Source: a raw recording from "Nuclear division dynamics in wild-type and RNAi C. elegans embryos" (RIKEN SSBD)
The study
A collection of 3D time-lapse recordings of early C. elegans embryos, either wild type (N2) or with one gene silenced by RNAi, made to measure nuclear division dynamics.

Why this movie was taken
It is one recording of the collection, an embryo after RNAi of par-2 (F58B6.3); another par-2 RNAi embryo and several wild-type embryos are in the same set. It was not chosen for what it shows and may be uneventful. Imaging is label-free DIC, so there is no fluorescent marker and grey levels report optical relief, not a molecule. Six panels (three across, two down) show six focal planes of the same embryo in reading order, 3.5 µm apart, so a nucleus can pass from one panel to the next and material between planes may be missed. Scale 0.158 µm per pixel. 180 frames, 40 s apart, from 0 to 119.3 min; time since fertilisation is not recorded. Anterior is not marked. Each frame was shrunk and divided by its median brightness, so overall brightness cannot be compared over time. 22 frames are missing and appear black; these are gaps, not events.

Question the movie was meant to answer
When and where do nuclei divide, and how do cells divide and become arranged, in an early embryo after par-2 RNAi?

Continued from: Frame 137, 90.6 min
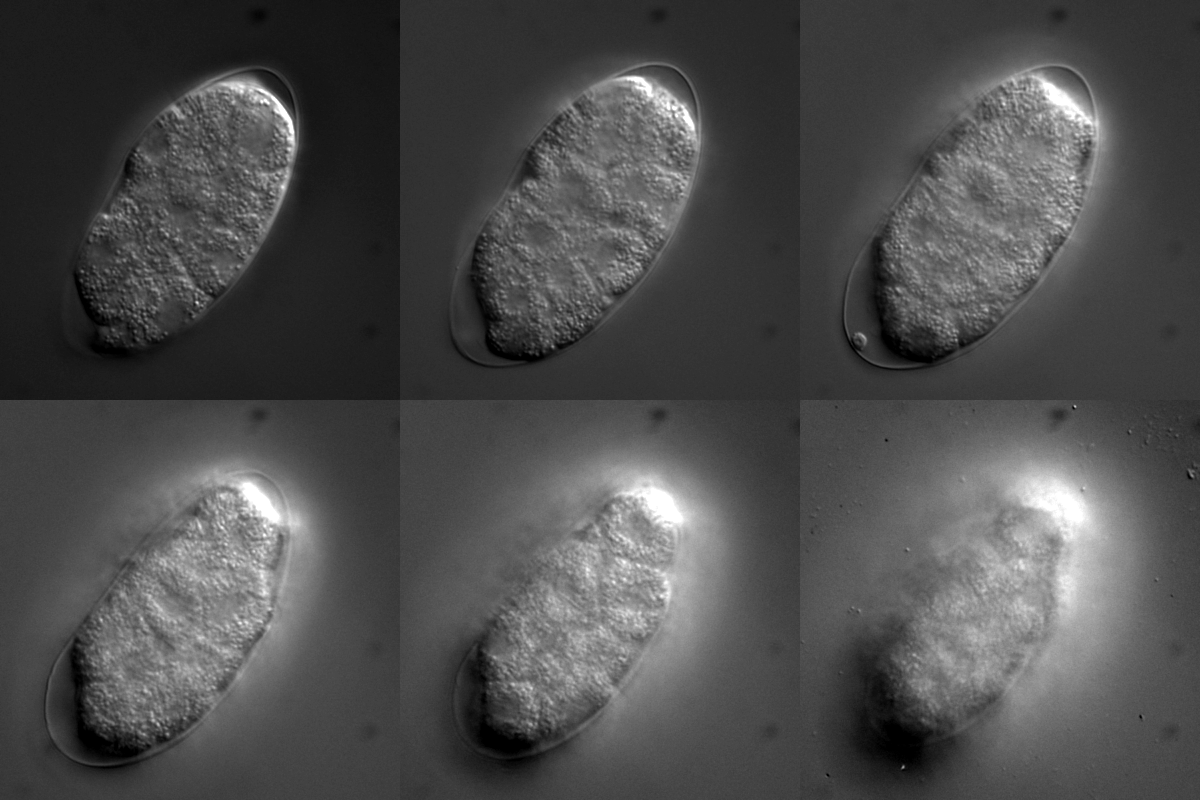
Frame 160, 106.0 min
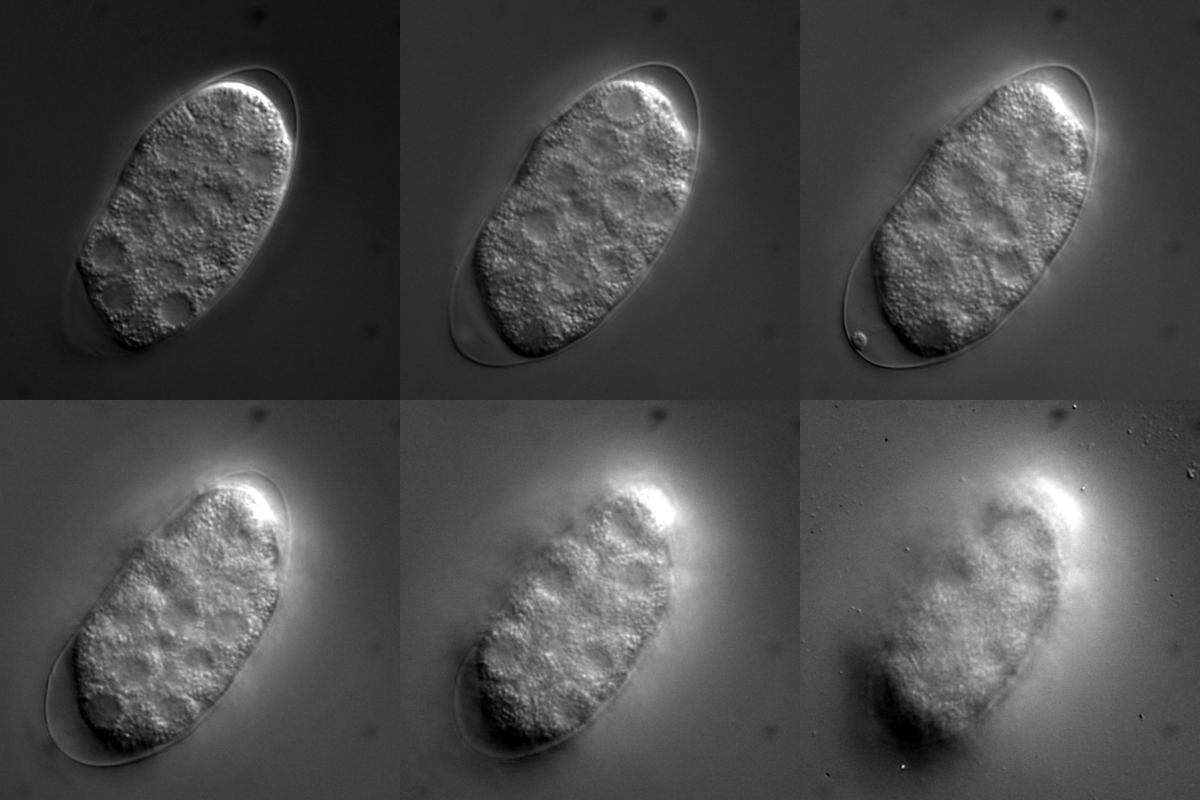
The embryo has completed its fifth mitotic round and is in a sixth interphase. Nuclei have reformed in shallow front cells and some posterior and flank cells by 93.3 min, and fill most of the embryo by 100.6 min. They become rounder and sharper mainly before about 101 min, probably through import and chromatin decondensation. The clearest are about 4-5 µm across, smaller than last round. I can distinguish roughly 20 or more across the planes, so the embryo has passed 16 cells, but a full 32 is unproven.

Deep cells at both ends may finish last: those at the front and posterior tips remain rounded and cleft at about 95-96 min, and deep front cells show clear nuclei by about 98-101 min. A lag of a few minutes thus remains possible between shallow and deep cells rather than between the ends, although blur limits timing in the deeper planes.

As cortical tension falls, adhesion probably helps flatten the flank notch and the bulging deep posterior cell into tight contacts by about 101 min. Nuclei then hold their places, with no clear envelope breakdown by 106.0 min.

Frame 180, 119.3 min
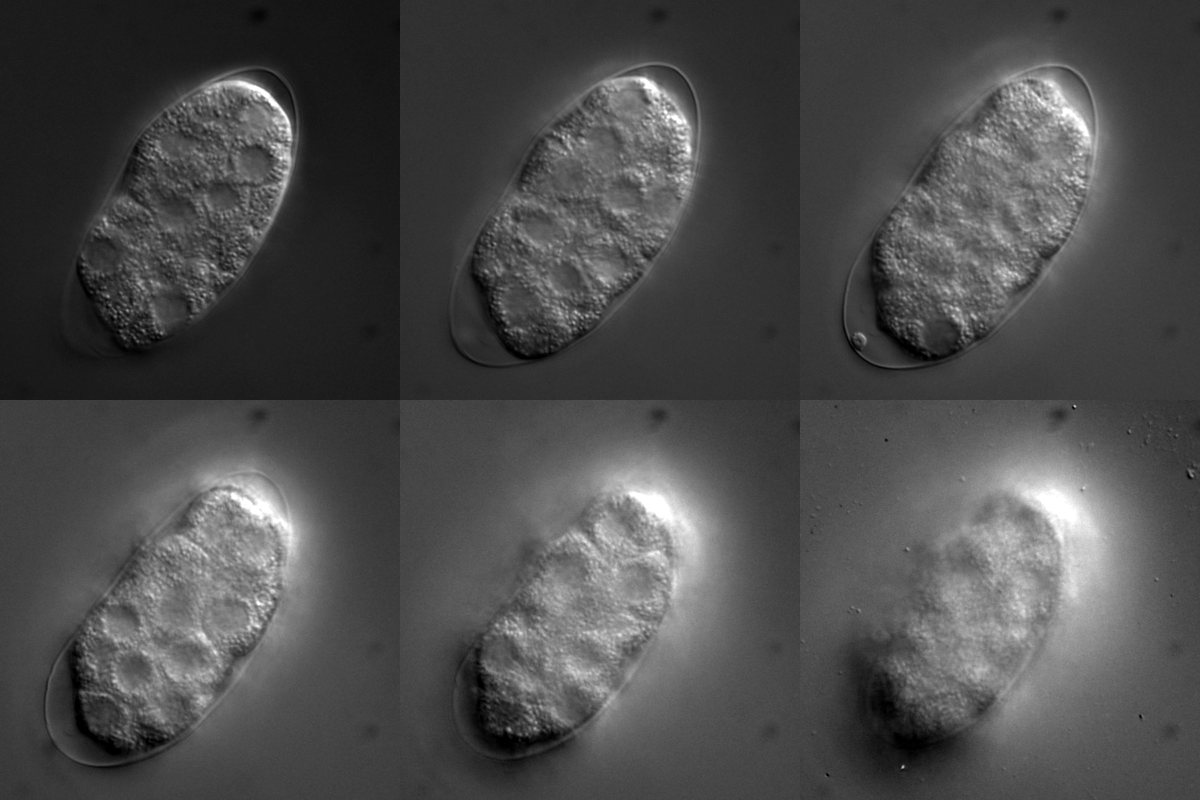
The embryo stays mostly in its sixth interphase, with mitosis perhaps just starting as the recording ends. Nuclei remain clear through 114.6 min. Between 117.3 and 119.3 min, several nuclei in the third plane, and one in a shallow flank cell, lose their borders, possibly through envelope breakdown. Nuclei at the putative anterior and deeper flanks stay distinct, but too few have changed to tell whether either end leads. Starting about 30 min after the last breakdown, this cycle would again be longer, but movement between planes could also hide nuclei.

The cells repack slowly. A shallow anterior nucleus sinks about one plane by 117.3 min, and another becomes clear in the third plane at that tip. Late on, deep posterior contacts sharpen and flank clefts deepen, probably as cortical tension rises; no new furrow or separated sisters are resolved.

The recording thus supports PAR-2 loss mainly through nearly equal first daughters, perpendicular transverse divisions and near-synchrony in the waves that could be timed. It does not establish later cell fates.

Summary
Cortical PAR proteins normally make the first *C. elegans* cells unequal by positioning spindles and setting division times. PAR-2 keeps anterior PARs off the posterior cortex. In this PAR-2-depleted zygote, actomyosin still forms a deep pseudocleavage furrow (0 min), which relaxes by 5.3 min as the pronuclei meet near mid-cell, probably drawn together by dynein. Their envelopes break down after 8.7 min, and the cell has divided almost equally by 15.3 min. Both daughters enter mitosis at about 26-27 min and divide crosswise, at right angles to each other, giving probably four cells by 34 min.

Further mitotic waves begin near 43, 63 and 87 min, with nuclei shrinking from about 8 by 12 µm in the two-cell embryo to 4-5 µm. Cells round and reopen clefts in mitosis, then flatten together in interphase, probably as cortical tension rises and falls. The embryo passes through probable eight- and 16-cell stages to at least 20 nuclei, with a sixth wave perhaps starting at 117-119 min.

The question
The movie answers this partly. Through four cells, timing and placement are fairly clear: near-equal daughters (15.3-24.7 min), envelope breakdown within about a minute (26.0-27.3 min), and crosswise divisions (28.7-34.0 min), although the posterior furrow is inferred from nuclear positions. The third wave (42.7-48.0 min) is nearly synchronous; eight nuclei are accounted for by 57.3 min. Later waves are visible, but cells and lineages cannot be fully followed because spindles are poorly resolved, planes are 3.5 µm apart and frames are missing. Anterior is not marked, but early ruffling and two probable polar bodies at one pole support the assignment. Other par-2 mutants also make equal daughters that enter mitosis together (PMC4319824). In one wild-type recording of the set, AB takes about 57% of the two-cell area and furrows a minute or two before P1, and P2 keeps its nucleus more than four minutes after the AB daughters lose theirs; the second par-2 recording shows the same perpendicular crosswise divisions as here.

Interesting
1. The zygote ruffles and pinches strongly, and its furrow shifts toward the putative anterior (0-4.7 min), yet its pronuclei meet centrally. Flow may start without PAR-2 but fail to maintain polarity. Shape changes are clear; flow is a guess. Imaging labelled myosin, PAR-6 and centrosomes would test it.

2. Near-synchrony lasts beyond the four-cell stage: traced nuclei at both ends break down within about three minutes in the fourth (62.6-65.3 min) and fifth (86.6-89.3 min) waves, neither end leading, while cycles lengthen from about 16 to 20 to 25 min. Similar cell sizes or shared cytoplasm without lineage differences could cause it; in wild type, cycle length follows cell volume differently in each lineage (PMC4309120). I am moderately sure of the timing, not its cause. Histone-labelled lineage tracing across several embryos, relating cycle length to cell volume, would separate these.

3. The four cells, born from perpendicular divisions, appear to nestle toward a tetrahedral packing (34.0-36.7 min), and neighbours probably shift again at 52-56 min. Division axes and shell confinement may set contacts. I am only moderately sure, since oblique contacts can mimic sliding. Membrane-labelled 3D imaging, with altered spindle orientation or the shell removed, would test it.

